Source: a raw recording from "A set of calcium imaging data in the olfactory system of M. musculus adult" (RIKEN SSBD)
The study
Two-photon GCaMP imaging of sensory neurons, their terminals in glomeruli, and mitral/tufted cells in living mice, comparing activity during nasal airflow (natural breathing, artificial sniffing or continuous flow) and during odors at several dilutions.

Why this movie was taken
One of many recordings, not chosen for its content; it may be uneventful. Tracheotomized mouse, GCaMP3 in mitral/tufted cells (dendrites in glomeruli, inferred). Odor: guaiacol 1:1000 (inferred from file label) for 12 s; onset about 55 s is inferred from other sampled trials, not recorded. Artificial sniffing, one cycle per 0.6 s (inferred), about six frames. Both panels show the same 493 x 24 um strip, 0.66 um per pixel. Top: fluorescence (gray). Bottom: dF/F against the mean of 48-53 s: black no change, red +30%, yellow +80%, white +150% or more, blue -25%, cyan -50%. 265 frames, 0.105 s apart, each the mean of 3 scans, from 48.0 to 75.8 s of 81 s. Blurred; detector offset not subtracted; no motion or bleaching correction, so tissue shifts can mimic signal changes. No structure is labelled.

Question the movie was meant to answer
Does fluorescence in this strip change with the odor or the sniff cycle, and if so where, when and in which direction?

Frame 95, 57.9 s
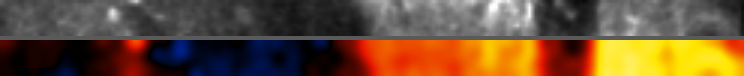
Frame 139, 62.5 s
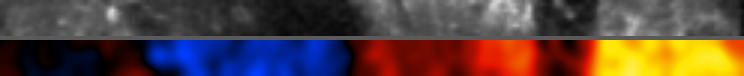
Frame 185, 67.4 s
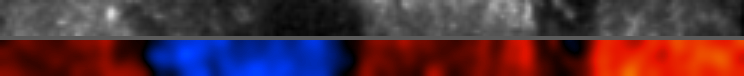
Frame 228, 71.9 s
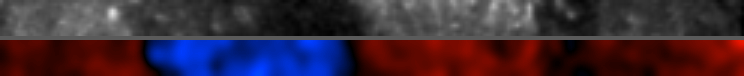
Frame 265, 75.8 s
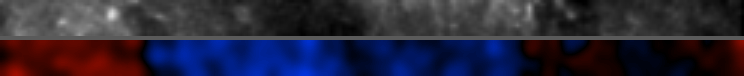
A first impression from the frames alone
The offset rebound appears as larger sniff pulses, with troughs falling back toward baseline. Seen: after the far-end step down, the second stretch peaks near 50% at 67.8 and 68.4 s, against late-odor peaks of 20 to 27%. At 69.4 s it is only slightly above its mean and at 71.8 s about at it, while 70.2 s is again strongly raised. The offset effect is therefore mostly a larger response per sniff, with little sustained calcium by about 2 s after offset. Inference: the gain on airflow input rises, through receptors recovering between sniffs or reduced presynaptic inhibition, more than the tufts depolarize tonically. Rebound after odor is known (PMC13066794), but a rebound carried by the airflow response would link the study's two stimuli.

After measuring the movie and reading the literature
After odor ends, each sniff's response swells
In one stretch of a mouse's olfactory bulb, the signal rebounded after a 12-second odor ended, mostly as larger sniff-by-sniff pulses, in three of four trials (clearly in two, weakly in one, not at all in one); what made the pulses grow is untested.

First, what could not be tested: no blank, pump-off or flow record exists, so the cause of the effect is open. One of the four trials also lacks it.

A glomerular stretch in mid-strip pulses with every artificial sniff before odor. Guaiacol lifts it strongly, the lift decays over about 10 s, and when the odor leaves it usually rises again. The first reader proposed that this second rise is mainly a bigger response per sniff.

The pixels support that in 3 of 4 trials. In the main movie pulse size goes from 0.417 late in odor to 0.608 after offset. Peaks rise about twice as much as troughs. The excess of peak over trough rise is 0.225, 0.244 and 0.109 in trials 23, 25 and 22, against at most 0.041 at times without an event and within +/-0.07 for simulated tonic steps sampled the same way. Trial 21 gives 0.006. The three-scan averaging and the display could not have produced this: the simulation covers coarse sampling, and the bottom panel agrees. Averaging may understate pulse size in all periods. Excerpting to 75.8 s hides the full recovery.

One part is wrong. Troughs stay above their late-odor level for about 3 s, and the mean is still raised at 2-4 s. The impression of quick loss came from stills on low phases.

The trough rise may just be larger pulses seen through a slow indicator: late odor and rebound share a floor near -0.3. But the answer depends on decay time. At 0.2 s, 37-46% of added drive is tonic; at 0.3 s, 15-23%. Against the pre-odor state, scaling alone fails without an implausible floor. So 'mostly phasic' is favoured, and 'no tonic part' is not shown.

Mechanism is untested. Airflow gain, falling residual odor and released inhibition all remain. Sniff phase stays about 25-30 ms early after offset, which could suit residual odor, yet it outlasts the rebound and period error may contribute. The near stretch rebounds too, tonically in two trials but with pulse growth in one, so it is not a clean contrast. Rebound size rises with trial number, but four trials cannot establish that.

The nearest paper opened is PMC13066794, which reports offset rebound in mitral/tufted glomeruli. What is left is the sniff-resolved split in one stretch. The likely source, Iwata et al. 2017, was not readable, so it may already show this.

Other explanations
1. Falling residual odor (about 35%): an adapted glomerulus responds more as concentration drops. For: the far stretch decays over seconds; sniff phase keeps an odor-period advance of about 25-30 ms after offset. Against: the advance outlasts the rebound to 74-75 s, and fitted pre-odor periods (0.5974-0.599 s) leave enough error to make a slow drift. Phase is not decisive.

2. Release of lateral or presynaptic inhibition as the far stretch falls (about 20%). For: timing within about 0.6 s. Against: trial 21's far stretch falls with no rebound.

3. Purely tonic depolarisation (about 7%): outside the simulated range in 3 of 4 trials. The measure can see a tonic rise: the near stretch rose with equal peaks and troughs in trials 23 and 25 (+0.206/+0.198; +0.141/+0.137). It was not uniform: in trial 22 the near pulse grew (+0.177/+0.125), in trial 21 it shrank slightly.

4. Mixed phasic plus tonic: cannot be excluded; it is the main uncertainty within the favoured reading.

5. Indicator nonlinearity: disfavoured by matched mean in 3 of 3 rebounding trials. That comparison spans different activity histories.

6. Airflow step at valve closure: flow not recorded. The first stretch stays silent; the near pulse grew in 1 of 4. About 7%, not excluded.

7. Motion, focus, brightness: under 3%.

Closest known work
NEAREST, opened: PMC13066794. OFF responses after odor in mouse mitral/tufted glomerular dendrites, including rebound excitation after suppression. Same: offset rebound in M/T glomerular tufts. Differs: awake, freely breathing, GCaMP6f; no split into sniff-locked and tonic parts in the passages read. Left as new: only that split, in 3 of 4 trials of one stretch under fixed sniffing.

PMC3578271 (opened): OFF calcium responses in juxtaglomerular cells; odor not timed to respiration.
PMC3610170 (opened): M/T GCaMP2; in awake mice sniff bursts at offset give apparent responses. Fixed artificial sniffing should reduce this, but flow was not recorded.
PMC8059884 (opened): inhalation-linked glutamate transients onto M/T dendrites, some outlasting odor; no rebound in passages read.
PMC7378796 (opened): sniff-locking of sensory and M/T calcium; no offset analysis found.
PMC11908152 (opened): non-monotonic concentration responses, relevant to washout; no match for offset or rebound.
PMC4672005 (opened): adaptation resembles lower concentration; cites an 'odor afterimage' paper (PNAS 2013, not read).

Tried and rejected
- Tonic-only rebound: rejected in 3 of 4 trials by no-event windows and simulated tonic steps.
- Sampling artefact (about 5.7 frames per sniff): simulated with random phase, range within +/-0.07 against 0.109-0.244 observed.
- Display scaling: bottom panel agrees.
- Offset timing: shifting windows by -0.4 to +0.8 s keeps peak rise above trough rise in 22, 23, 25.
- Indicator nonlinearity: matched mean.
- Spill-over from the tip near the far stretch: effect is larger at x 360-480 than at 480-532.
- Motion: rejected.
- 'In all guaiacol trials': rejected, trial 21 lacks it.
- Deconvolution as proof of no tonic part: inconclusive, depends on decay time.
- Sniff phase as proof of odor or airflow origin: inconclusive.
- All 10 searches used; source paper not reached.

